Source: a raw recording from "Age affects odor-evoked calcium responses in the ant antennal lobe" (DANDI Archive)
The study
The authors image calcium in the antennal lobe of living clonal raider ants (Ooceraea biroi) during odour stimulation, and ask whether odour coding differs between young, nurse-like ants (about two weeks old) and older, forager-like ants (about two months old). Stimuli were five general odorants, two alarm pheromones, or the paraffin oil solvent.

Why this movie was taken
It is one solvent-control recording of many, from a 61-day-old worker given paraffin oil alone, triggered from 2.4 to 7.4 s. GCaMP6s (brighter when calcium rises) is in Orco-positive olfactory sensory neurons, whose axons end in the glomeruli. Right antennal lobe, two-photon; up is lateral, right is anterior, but the picture may be rotated or mirrored. Top row: mean of 4 planes, 25-70 µm deep; bottom row: mean of 4 planes, 85-130 µm deep. Left: fluorescence, contrast set separately for each row. Right: change from the first 3 volumes (dark grey none, brighter a rise, black a fall). 40 volumes, 1.21 s apart, 0 to 47.18 s; 0.385 µm per pixel. Aligned in x and y only: depth shifts can give flicker or bright and dark mottling, and bleaching slow dimming. Glomeruli outside these planes are missed.

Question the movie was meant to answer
Does calcium in the antennal lobe change when the solvent alone is delivered, and if so, when and where?

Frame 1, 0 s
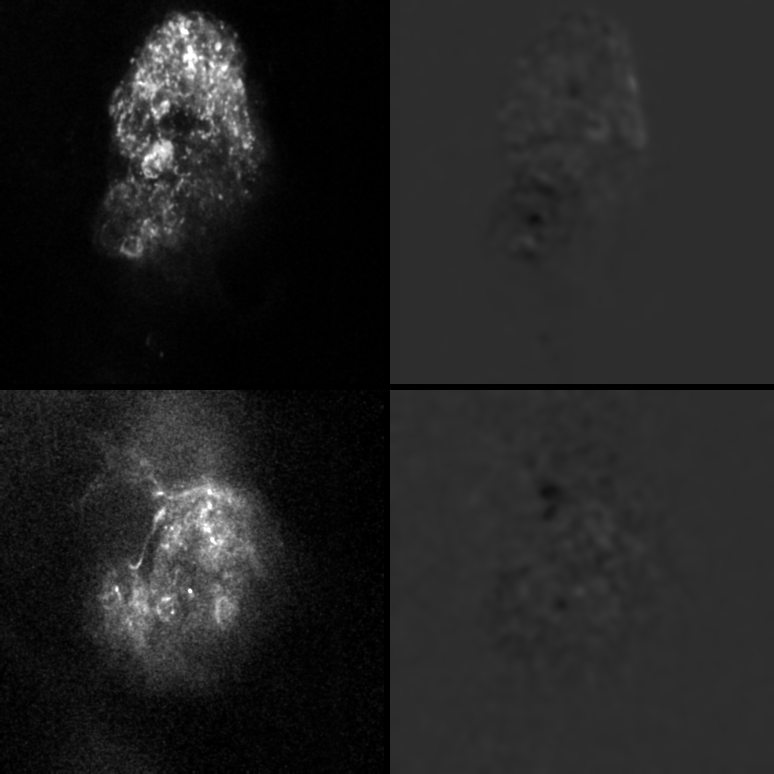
The ant's antennal lobe is its first olfactory relay, and here we see only its sensory input. Each olfactory sensory neuron in the antenna typically pairs one odorant receptor with the co-receptor Orco. Odour binding opens the receptor channel, spikes travel down the axon, and calcium enters the terminals, driving transmitter release. From other work, axons sharing a receptor converge on one glomerulus, and this species has about 500 glomeruli, so an odour is read as which ones brighten. Projection and local neurons carry no GCaMP6s and stay invisible.

The shallow planes hold densely packed, punctate axon terminals, including one compact, bright glomerulus near the middle. In the deeper planes, axon bundles curve along the lobe's edge and terminals outline ring-like glomeruli. This resting brightness mixes sensor expression, axon density and resting calcium, so it does not rank activity.

The lobe is at rest, 2.4 s before the trigger. The change maps show only faint mottling and small paired bright and dark patches, more like slight tissue motion than a glomerulus firing. Paraffin oil alone will test whether solvent vapour, airflow or contaminants excite these axons; the sensor cannot easily reveal the cause.

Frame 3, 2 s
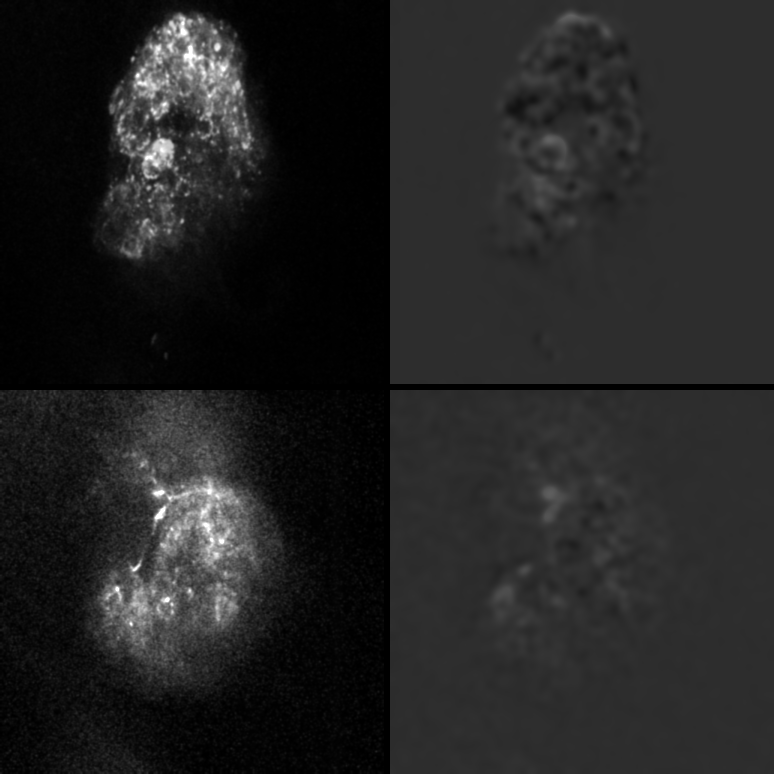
The sensory axons show no convincing response, and the lobe is probably being shifted slightly in depth by the living ant's own movements, perhaps muscle activity or haemolymph pumping. The compact glomerulus in the shallow planes dims at about 1 s, then brightens at 2 s mostly as a rim, while terminals around it turn darker or brighter in a fine mosaic. In the deeper planes the axon bundle at the lobe's edge sharpens as a nearby bright spot fades, as expected if different tissue slides through the planes. Axons firing together should instead brighten a whole glomerulus and then decay over a second or more.

These three volumes also define the baseline, so a rise in one must be offset by falls in the others. The solvent trigger is only now starting, leaving almost no time for vapour to reach the antenna and for GCaMP6s to brighten. This flicker sets the level a solvent response must exceed.

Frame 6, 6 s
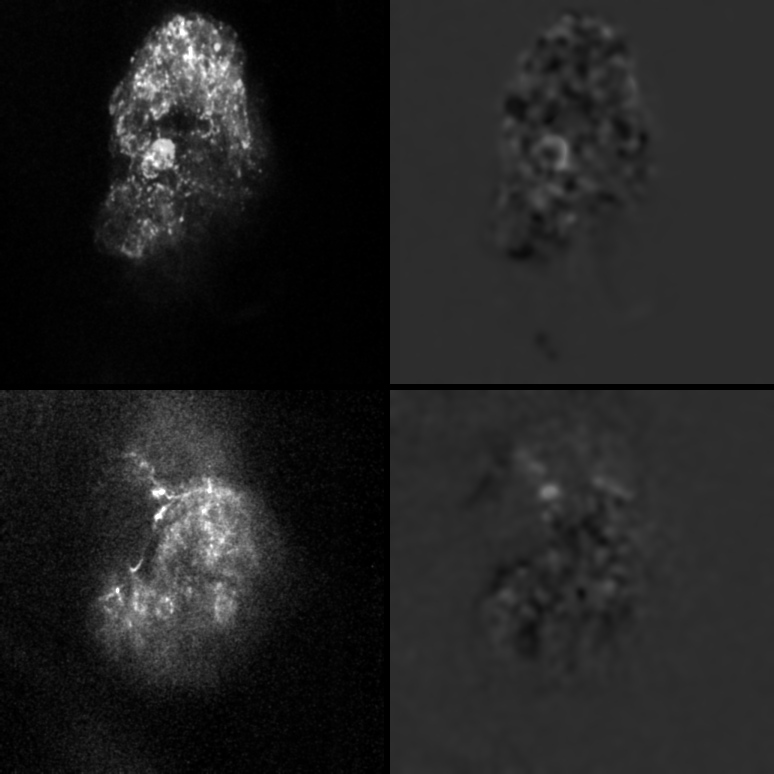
About 3.6 s into the solvent pulse, the sensory axons still show no clear odour-like response, although GCaMP6s has had time to report a strong one. No whole glomerulus brightens in either depth range. The compact shallow glomerulus keeps its bright rim and dark core, a pattern already present as the trigger began, so its terminals are probably sitting at a slightly different depth rather than firing together.

The mottling strengthens from 4 to 6 s, with dark patches spreading through the deep neuropil. Tiny specks outside the lobe vanish at 6 s, which fits tissue sliding through the planes. Suppressed calcium or bleaching could contribute to the dimming, but neither readily explains the adjacent rises.

One spot on the deep axon bundle brightens steadily, joined by a thin line along the lobe's edge. Axonal calcium is possible, but the rise began by 2 s and no connected glomerulus visibly follows, so slow depth drift seems likelier.

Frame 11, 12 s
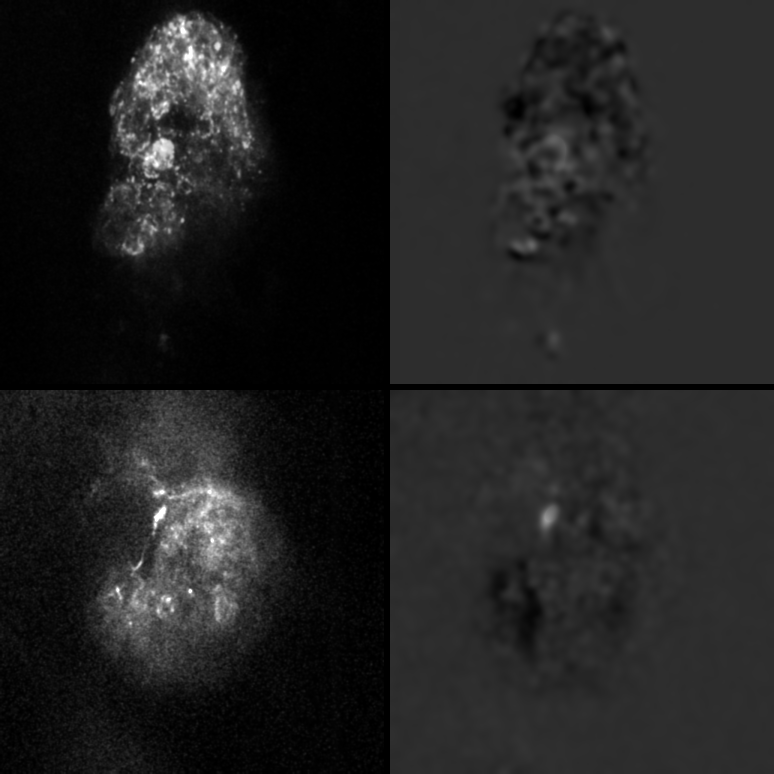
The solvent pulse ends at 7.4 s, and the sensory axons show neither a clear ON response nor an OFF response in the glomeruli by 12 s. The one distinct rise is in the deep axon bundle: a short, elongated segment beside the earlier spot jumps by nearly half at 10 s, peaks about 75% above its starting level at 11 s and holds half of that or more at 12 s, while the earlier spot, still up by about 40% at 11 s, drops back within one volume. This rise falls when an odour response would still be strong, so a late burst of calcium in a few axons is possible, but no glomerulus visibly brightens with it.

Tissue movement explains more of this. A fine branch beyond the lobe's edge comes into view at 10 s along with the segment, as if a new layer of axons had entered the planes, although axons shared by both could also brighten them together. By 12 s the deep mottling has softened on one side, and the compact shallow glomerulus has changed its rim pattern. A paired bright and dark edge has appeared at the lobe's far end, and specks outside the lobe have returned. The earlier spot's retreat means the movement is not simply the steady drift suggested before. The deep neuropil nearest the bundle's lower end darkens to about 20% below its start, probably from displacement, though lowered calcium or bleaching could contribute.

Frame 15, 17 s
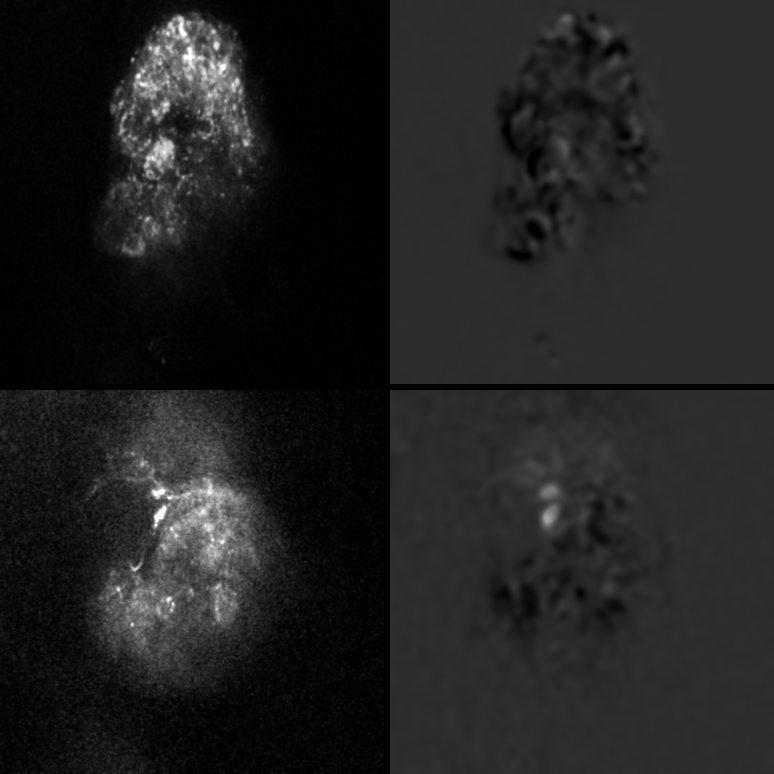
The sensory axons still show no solvent response 5 to 10 s after the pulse ended, and a sudden tissue movement probably accounts for the largest change. The compact shallow glomerulus keeps its bright rim through 16 s. Within one volume, at 17 s, one flank turns into a dark crescent, while the bright edge at the lobe's far end becomes a pair of dark patches. Many glomeruli falling silent together would dim as whole units; one-sided crescents fit terminals shifting relative to the planes.

In the deep axon bundle, the spot that had faded by 12 s returns at 13 s and stays bright beside the elongated segment. At 17 s the thin strand below them fades as a fine branch beyond the lobe's edge becomes clearer, as if different axon stretches had entered the planes. Sustained calcium in a few axons remains possible, but still no glomerulus brightens with them. The dark deep neuropil lightens and darkens between volumes, arguing against bleaching alone.

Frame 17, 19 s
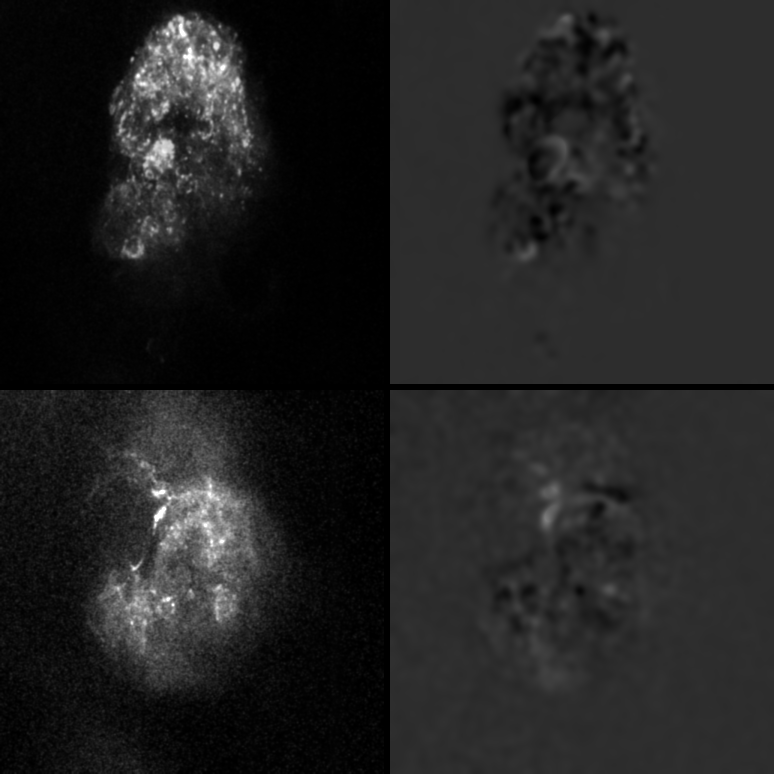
The sensory axons remain without a recognisable solvent response 11 to 12 s after the pulse ended, and the lobe is probably still shifting. In the shallow planes, the dark crescent on the compact glomerulus gives way at 18 s to a brighter rim, which by 19 s again encloses a darker core. At the lobe's far end, terminals stay dark through 18 s, then form a bright crescent at 19 s. Calcium could rise that fast. In the related honeybee, sensory axons end mainly in the outer part of each glomerulus (PMC4148592), so firing might light only a rim, but it should be the whole rim rather than one edge.

The deep axon bundle weakens the case for sustained calcium. Its upper spot holds at 18 s and then weakens, while the elongated segment dims over both volumes, to about a third above its start at 19 s, and becomes a curved edge. At 19 s parallel dark and bright arcs appear along the neighbouring lobe margin, as expected if the margin itself moved, and the fine branch beyond the lobe fades. A faint, diffuse rise at the opposite end of the deep neuropil has no glomerular outline, so it too is probably displacement.

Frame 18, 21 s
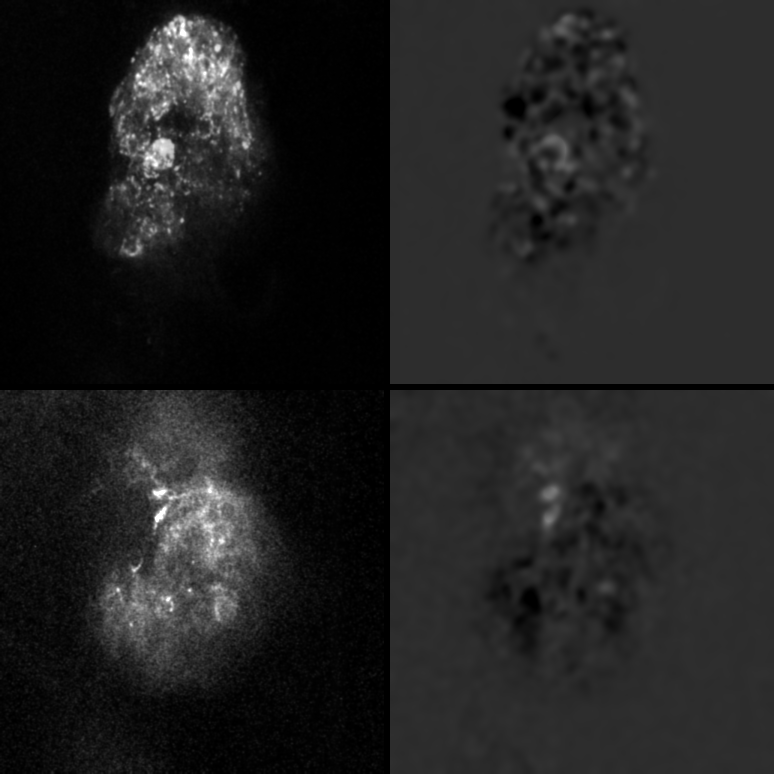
The sensory axons still show no recognisable solvent response about 13 s after the pulse ended, and the lobe has probably shifted again within a single volume. The parallel arcs along the deep lobe margin vanish, as does the diffuse rise at the opposite end of the deep neuropil. The shallow far-end crescent fades too. Such abrupt, simultaneous losses fit tissue moving back through the planes better than calcium being cleared from many terminals.

Near the lower end of the deep axon bundle, one patch of neuropil darkens sharply, as does a spot on the shallow lobe's flank. Falling calcium cannot be excluded, but displacement of bright terminals is likelier. The compact shallow glomerulus loses much of its dark core yet keeps a partial rim, so it still does not brighten as a whole.

In the bundle, the upper spot strengthens again and the curved edge shortens to a compact segment. Brief axonal calcium remains possible, but no glomerulus visibly brightens with them.

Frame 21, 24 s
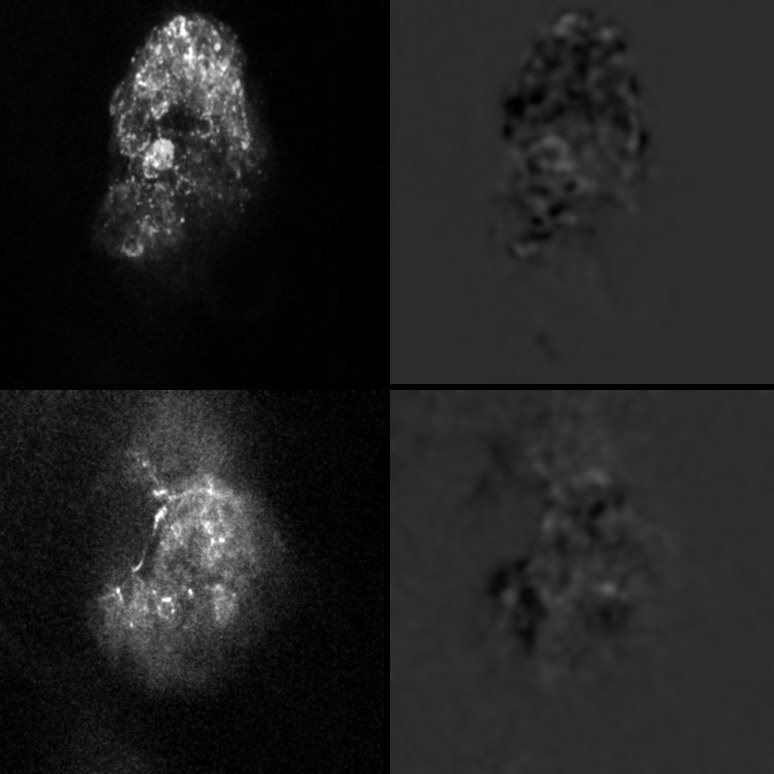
The sensory axons remain without a recognisable solvent response about 17 s after the pulse ended, and the deep axon bundle now gives better evidence that the lobe is moving. Its upper spot fades at 22 s and partly returns at 23 s, and by 24 s both rises have nearly gone. Meanwhile the thin strand below them becomes a continuous line down toward the lower neuropil. Different stretches of the same axons probably entered the planes; calcium clearance could dim the spots, but would not by itself reveal the strand.

The dark patch near the bundle's lower end lasts through 23 s, then softens and breaks up around a small brighter spot at 24 s. Its persistence leaves reduced calcium possible, but this mixed pattern favours displaced terminals. One small deep spot stays raised throughout beside a darker patch, without filling a glomerulus. The compact shallow glomerulus keeps its partial rim.

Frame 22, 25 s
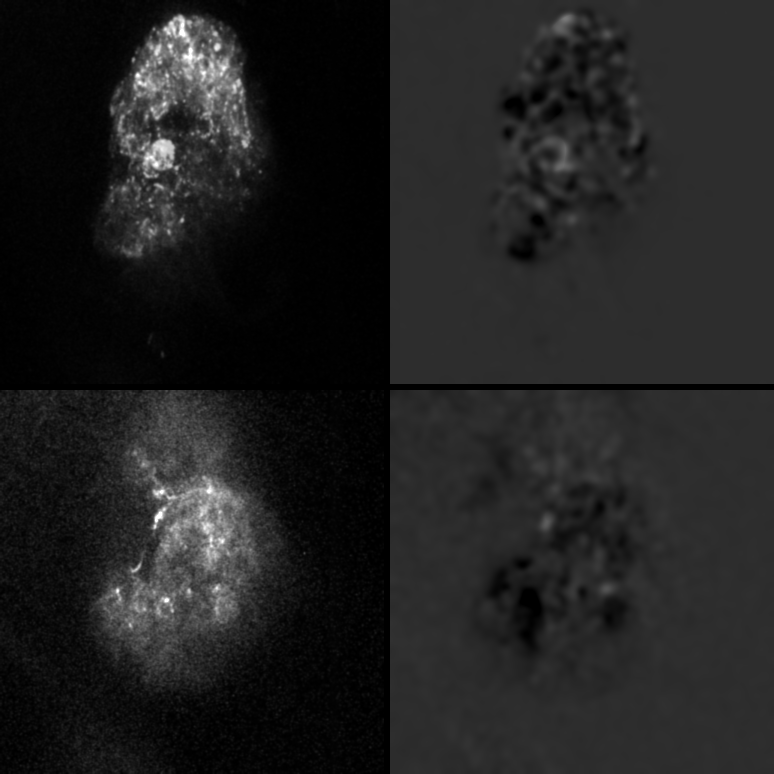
The sensory axons still show no recognisable solvent response 18 s after the pulse ended, and another quick shift of the lobe best explains what changed. At the shallow lobe's far end, the terminals outlining a small ring-like glomerulus lose that outline within one volume, leaving a dark patch, while the specks outside the lobe reappear. Calcium clearance could dim the ring, but would not restore structures beyond the neuropil.

In the deep planes, the middle of the thin axon strand drops out again, leaving a short hook at its lower end, as the compact segment above regains a modest rise. The small brighter spot near the bundle's lower end disappears, and the dark patch around it merges into one elongated, deeper loss. Lowered calcium there cannot be excluded, but its reversal of the softening seen at 24 s, together with the strand's break, favours terminals displaced from the planes.

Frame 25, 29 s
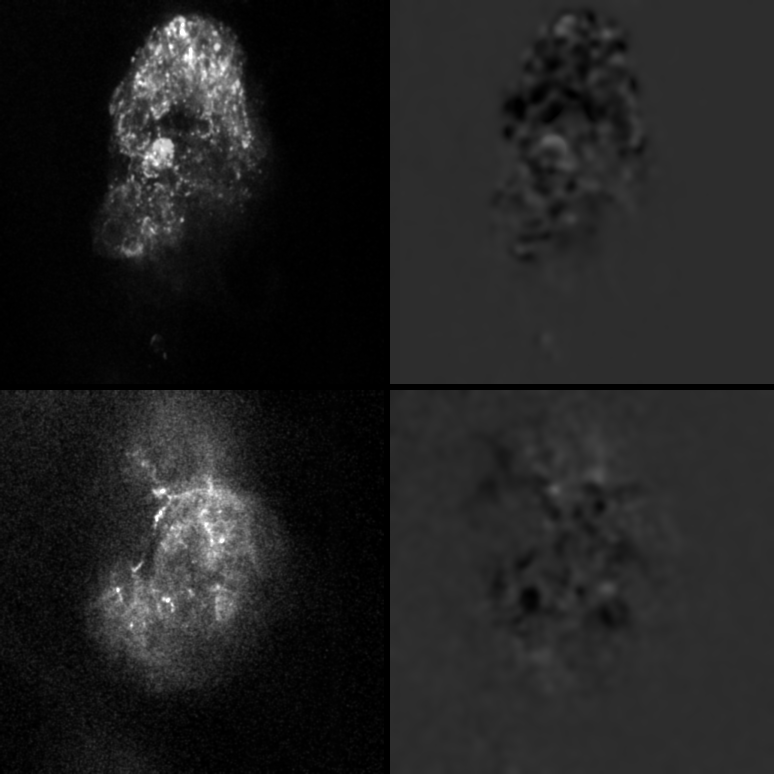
The sensory axons still show no recognisable solvent response about 22 s after the pulse ended, and the lobe seems to be partly returning from its earlier displacement. In the deep planes, the elongated loss near the bundle's lower end holds through 27 s, eases at 28 s and shrinks to a round spot by 29 s. Recovering calcium could do this, but the bundle changes too: its raised segment gains a dark partner at 27 s and is gone by 29 s, as the lobe margin and a short process rising from it sharpen. Axons sliding through the planes explain both.

In the shallow planes, the small far-end glomerulus regains its ring from 27 s without filling in. The specks outside the lobe are also visible at 29 s, so their appearance does not depend on that ring being lost, and the tissue probably tilts or deforms rather than moving rigidly. The small deep spot remains raised beside its dark patch; steady calcium in a few terminals remains possible there.

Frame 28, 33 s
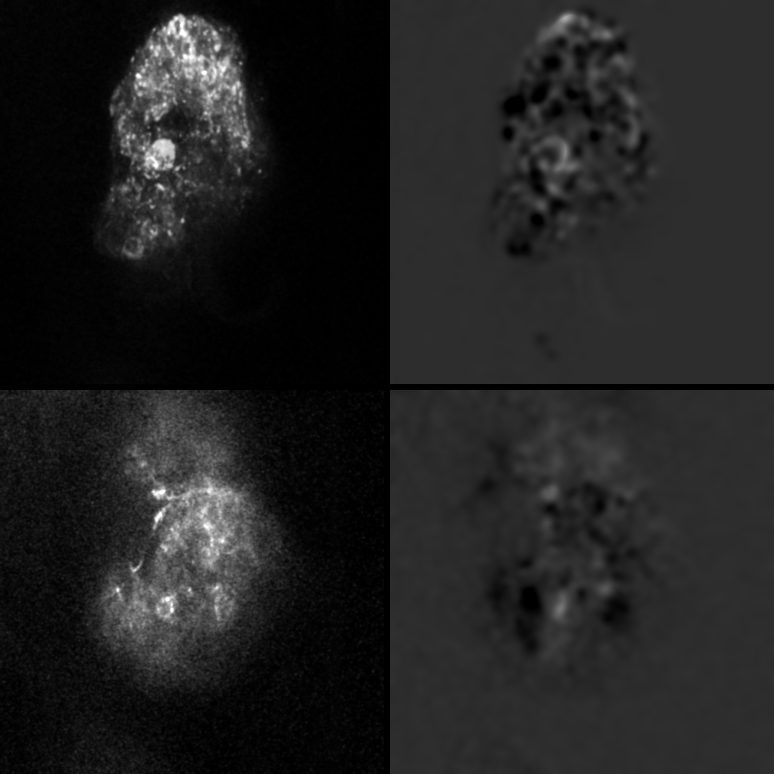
The sensory axons still show no recognisable solvent response about 25 s after the pulse ended. The lobe is probably moving away from its baseline position again, so the return suggested at 29 s was brief. In the shallow planes, the far-end glomerulus brightens slightly along its ring at 30 s, then turns into a dark patch at 31 s as the specks outside the lobe vanish. From 31 s the terminals at the lobe's opposite margin form a bright rim, and by 33 s the compact glomerulus's partial rim has grown into a nearly closed ring around a darker core. Coordinated firing would not produce that pattern, because this glomerulus is filled with terminals at rest.

In the deep planes, the loss near the bundle's lower end lengthens again. A small glomerulus beside it brightens on one side at 30 s, and by 33 s its outline and its centre are both up by roughly 20%. This is the likeliest candidate for a local calcium rise. Its hollow look does not argue against that, since its terminals already form a ring at rest. The adjoining loss and the simultaneous changes at the shallow margin still favour tissue sliding into the planes, and the delay argues against a solvent response.

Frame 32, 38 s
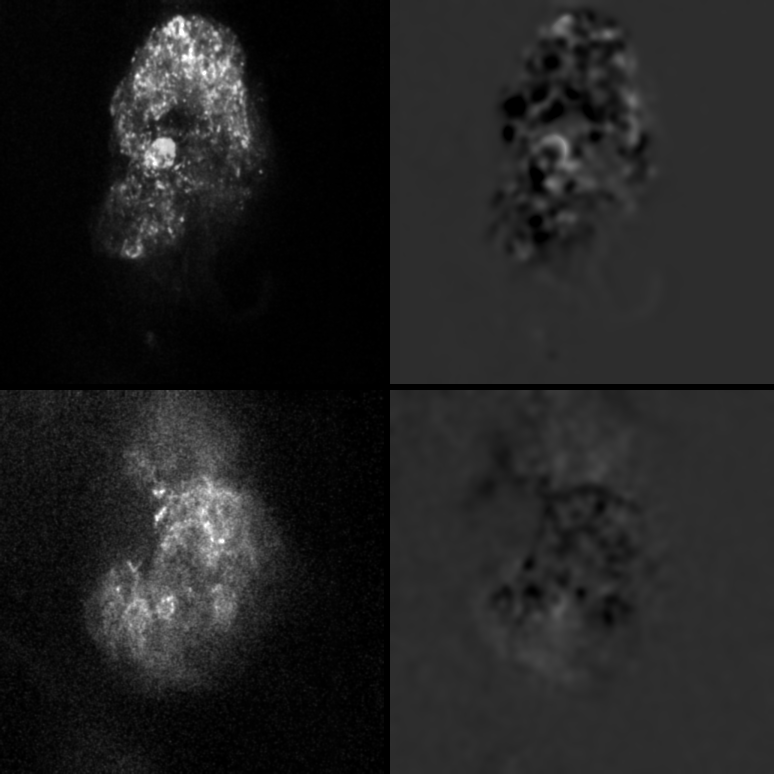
The sensory axons still show no recognisable solvent response about 30 s after the pulse ended, and the deep lobe seems to have moved to a different depth. The large loss near the bundle's lower end holds through 34 s, then breaks into small spots at 35 s, and ring-like glomeruli become visible there. Recovering calcium could brighten those terminals, but by 38 s the axons along the lobe margin have faded into a thin dark arc, the strand below has largely disappeared, and the lower neuropil shows a faint, diffuse rise. Tissue sliding through the planes explains all of these together.

The small glomerulus that was the likeliest calcium candidate stays up by about 20%, centre and rim alike, through 36 s. At 38 s it falls to about half of that in the same volume as the larger shift, so the drop is probably displacement rather than calcium being cleared. Its sustained rise therefore remains unexplained.

In the shallow planes, the far-end glomerulus loses its dark patch, while the compact glomerulus's ring opens into a crescent. Dark spots persist along one flank, where bleaching or lowered calcium could add to displacement.

